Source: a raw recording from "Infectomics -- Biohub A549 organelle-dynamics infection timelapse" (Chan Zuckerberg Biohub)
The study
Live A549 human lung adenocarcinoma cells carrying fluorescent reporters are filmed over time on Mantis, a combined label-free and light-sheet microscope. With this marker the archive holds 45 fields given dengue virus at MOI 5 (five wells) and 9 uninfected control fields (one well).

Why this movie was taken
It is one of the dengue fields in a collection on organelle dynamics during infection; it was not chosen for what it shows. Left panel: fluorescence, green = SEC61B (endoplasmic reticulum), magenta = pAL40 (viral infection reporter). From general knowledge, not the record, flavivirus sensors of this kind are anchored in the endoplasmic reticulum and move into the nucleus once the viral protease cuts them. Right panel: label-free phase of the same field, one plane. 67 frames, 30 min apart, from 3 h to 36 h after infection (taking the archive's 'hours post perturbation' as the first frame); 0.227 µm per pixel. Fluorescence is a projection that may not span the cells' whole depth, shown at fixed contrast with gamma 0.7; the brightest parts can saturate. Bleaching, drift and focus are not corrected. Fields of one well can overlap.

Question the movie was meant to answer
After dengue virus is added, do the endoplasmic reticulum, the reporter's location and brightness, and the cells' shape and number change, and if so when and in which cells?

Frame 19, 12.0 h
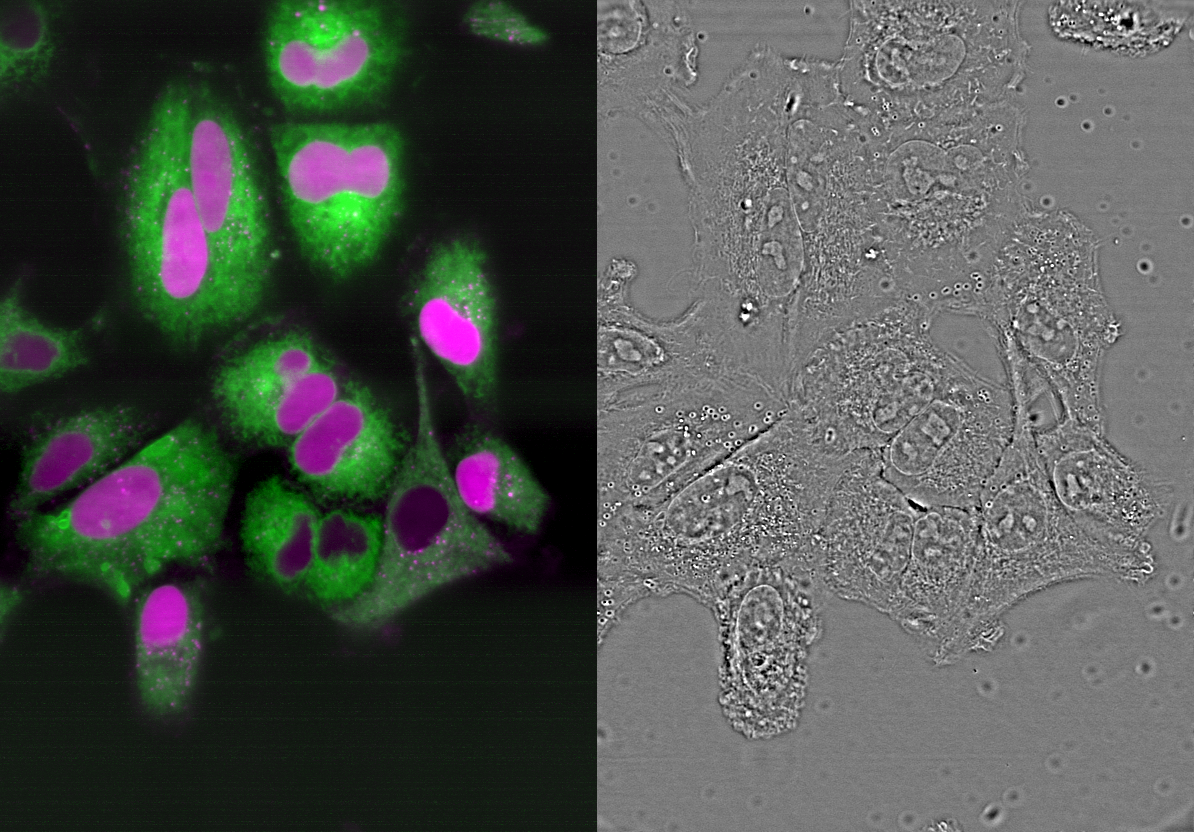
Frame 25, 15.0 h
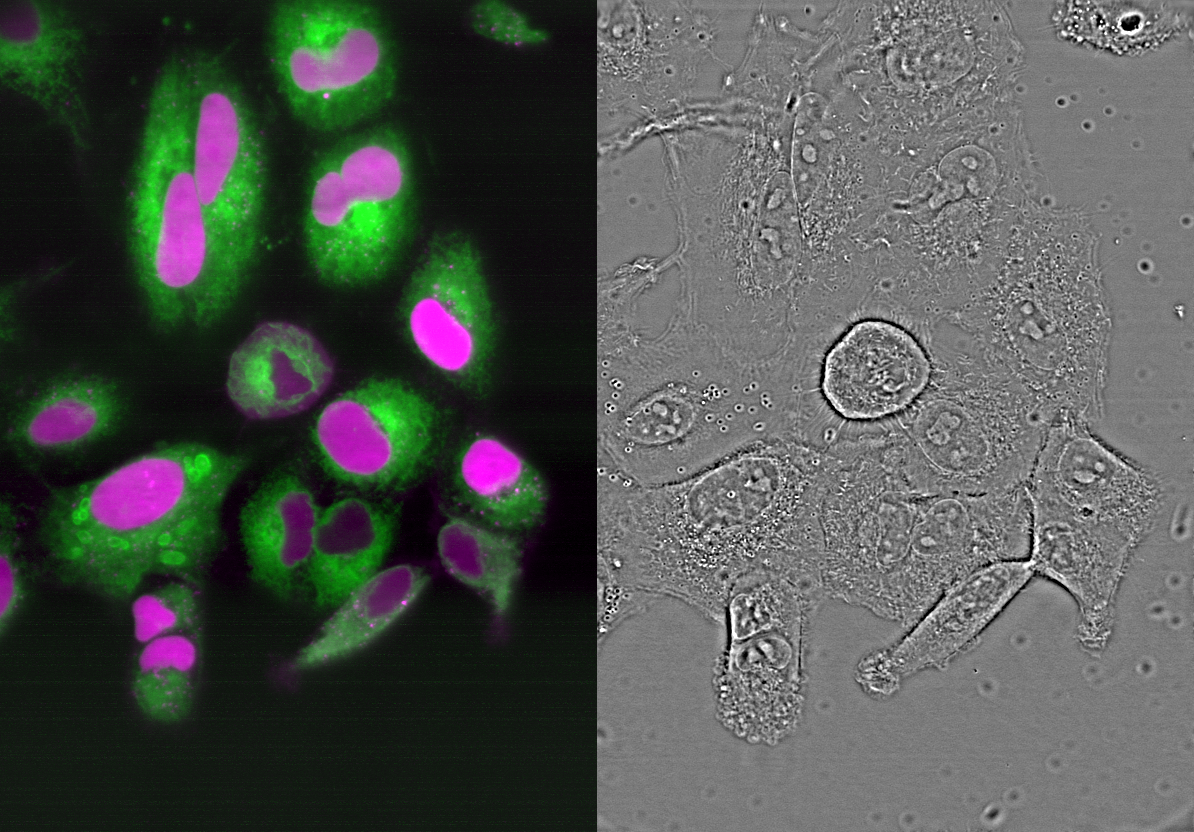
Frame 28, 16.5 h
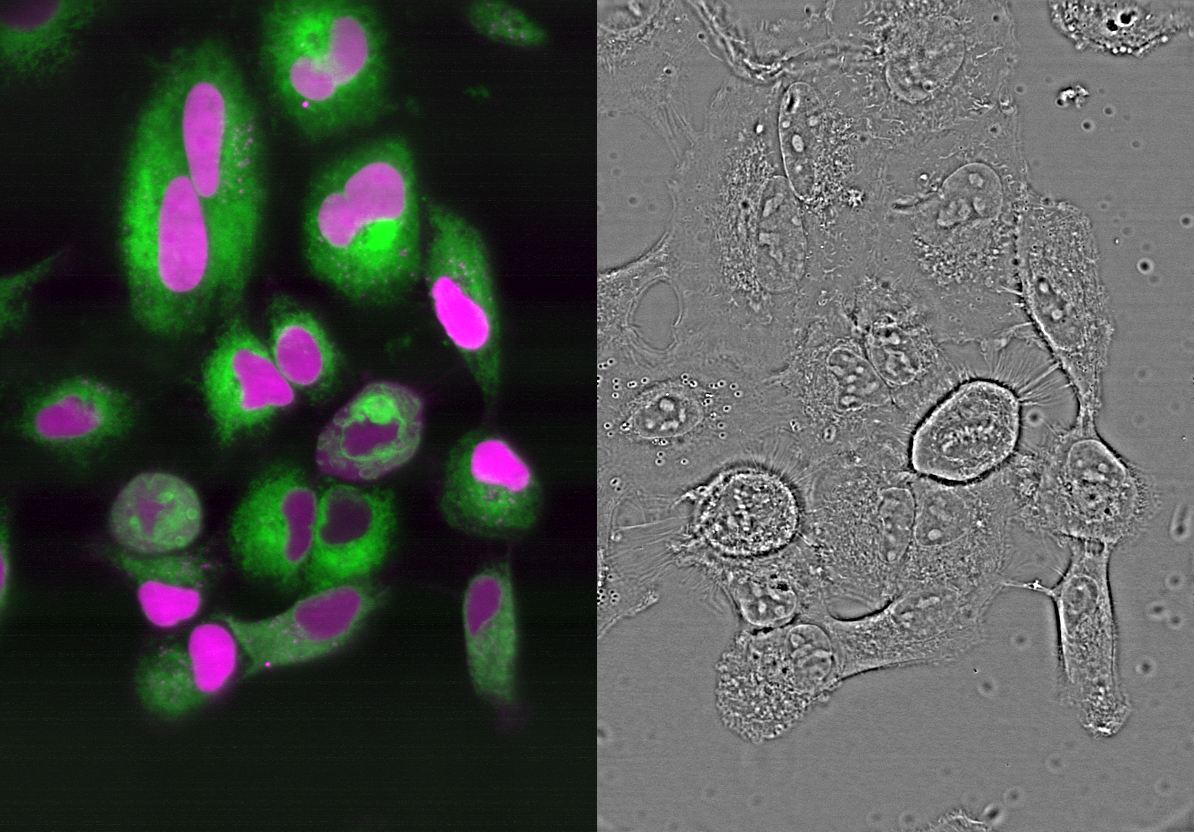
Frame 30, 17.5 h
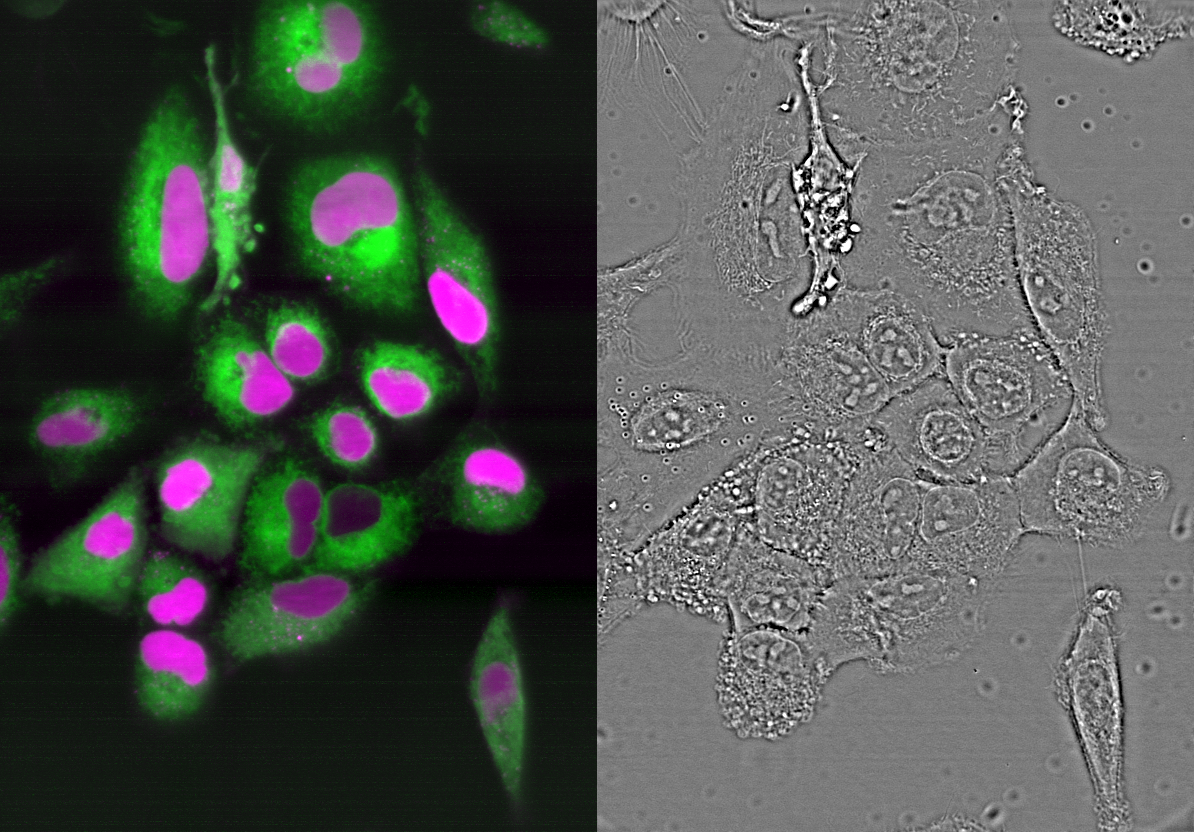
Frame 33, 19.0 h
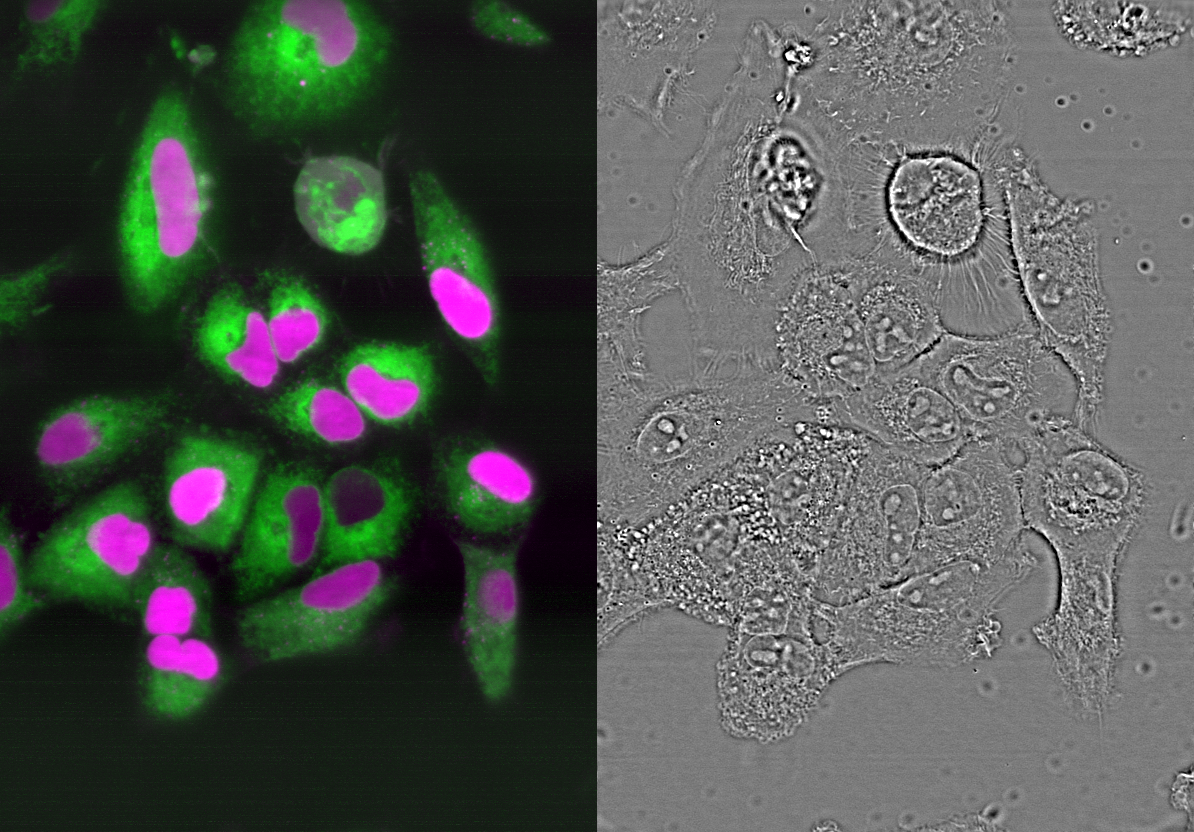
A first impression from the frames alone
SEC61B rings form in one infected-looking cell, survive mitotic entry, and both daughters later collapse together. The frames show bright SEC61B patches from about 11.5 h that resolve into rings and ovals by 13-15 h. Several are still visible when the cell rounds at 16.5 h. They become hard to find in the daughters by 17.5 h, and both daughters turn into blebbing bodies within the same half hour at 21.5 h. ER normally reorganises strongly in mitosis, so rings that outlast entry suggest a stable membrane structure such as whorls, dilated cisternae or a viral membrane compartment. Inference: a shared inherited load (viral genomes, damaged ER or a stress programme) sets a common death clock in sisters. One pair cannot separate this from local stress or chance, and SEC61B overexpression can also make organised ER.

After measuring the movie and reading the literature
ER rings seen through one cell division
In one dengue-treated cell the endoplasmic reticulum showed bright rings a few micrometres across for about six hours, rings were seen in both daughters just after division and were almost all gone half an hour later, and both daughters died together about four hours after that.

The claims that matter most could not be tested here: no viral marker, stress marker or electron microscopy exists for this cell, and the sister-death comparison over all fields was not run. The one additional sister pair I tracked came out against a shared death clock.

What is seen is clear but is one cell. At the left of the field, a large cell has smooth endoplasmic reticulum at 10.5 h. Patches appear at 11 h and become bright SEC61B rings and ovals, a few micrometres across, that last until the cell rounds. The brightest SEC61B rises from 1.5-1.8 times the cytoplasmic median to about 3.1. Object counts from the same mask are weak evidence, because it also returns up to six objects before rings are visible. The viral reporter is not concentrated in the rings, and one phase plane shows no clear vacuole. The nuclear reporter rises from 57 at 9 h to 177 at 15.5 h; controls show no strong nuclear signal. The cell is probably infected, by inference.

About four rings are visible in the round cell at 16.5 h, two or more in each daughter at 17.0 h, about one in total at 17.5 h, and none clear by 18.5 h. This is 1 of 1 ring-bearing cell followed through division. Disassembly around mitotic exit is the simplest reading; loss from the imaged depth as the cells flatten remains possible, and single rings cannot be matched between half-hour frames.

Both daughters are intact at 21.0 h and blebbing at 21.5 h. Of the two tracked sister pairs with a death, one died together and one did not: in field B4 a daughter died about 4 h after division while its sister was alive at least 5.5 h later. The rings were already gone about 3-4 h before the deaths.

No ring cluster was seen by eye in three other dengue and two control fields, but the automatic detectors failed, so absence rests on sampled viewing. In the main movie at 12.5 h, only one of eight nuclei with reporter at or above this level belonged to a cell with rings. With one positive cell, no association with dengue can be claimed.

The best reading is stacked or whorl-like ER, as described under drug stress with Sec61β as a marker (PMC8026990). Overexpression artefact and ER-wrapped vesicles remain serious rivals. What is left as new is narrow: one cell with ER rings on both sides of a division, lost around mitotic exit. Scoring all 54 fields, faster imaging through divisions and electron microscopy would decide it.

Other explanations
1. Organised smooth ER from the fluorescent SEC61B itself, unrelated to virus (about 20%). For: known with tagged ER proteins; only one cell. Against: median cytoplasmic SEC61B was 61-70 at frames 14-22, with no rise at onset, though it was 81 at frame 13 and 77-84 at frames 24-26; SEC61B overexpression is reported not to raise whorl formation.
2. ER wrapped round, or dilated into, vesicles, vacuoles or engulfed debris (about 18%). For: ring shapes, some first seen at the margin. Against: no clear phase vacuole, but one plane may miss it; vacuolated cells elsewhere look different, with dark holes and thin walls.
3. Dengue convoluted membranes or replication compartments (about 8%). For: timing. Against: 7 of 8 comparable reporter-positive nuclei belong to areas without rings; no viral marker.
4. Projection of margin folds or ruffles (about 4%): see tried_and_rejected.
Deaths: chance, local stress, death linked to recent mitosis, or ordinary sister similarity. One concordant pair cannot separate them.

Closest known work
Nearest, opened in passages: PMC8026990. Strong ER stress induces ER whorls containing the Sec61 complex and PERK; GFP-Sec61β is a whorl marker; stressor withdrawal is followed; herpes-infected cells are cited as having whorls. Same: discrete SEC61B structures. Different: drug stress in NRK cells; the passages read do not treat dengue or passage through mitosis. Left as new: rings on both sides of one division in one dengue-treated cell.
Opened in passages: PMC9640912, dengue protease reporter with ER marker in live cells; nuclear reporter from about 8 h and rising ER signal; the passages returned describe no ring or whorl.
Search openings only: PMC8430881, loose dynamic OSER; PMC8540793, dengue convoluted membranes; PMC6303304, sister correlations in division and apoptosis timing.

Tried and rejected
Three automatic ring or spot detectors over six movies fired on edges, nuclear rims, debris and blebs and failed the positive control; discarded. The first mask mixed in neighbours; replaced by a check, which still has false positives. Saturation and repeated frames: excluded for this crop.
Projection and sampling: rings persist over about ten frames, keep closed outlines away from the margin and appear in both daughters, so noise or a single fold seen end-on is unlikely; but a projection cannot separate a hollow shell from a cup or fold, and rings lost after division could have left the imaged depth as the cells flattened. Gamma and contrast were undone only approximately. With 30-min frames, dissolution and reassembly between frames 28 and 29 cannot be excluded.
Field B3 and two control fields were not opened. Controls show no strong nuclear reporter in the frames viewed.

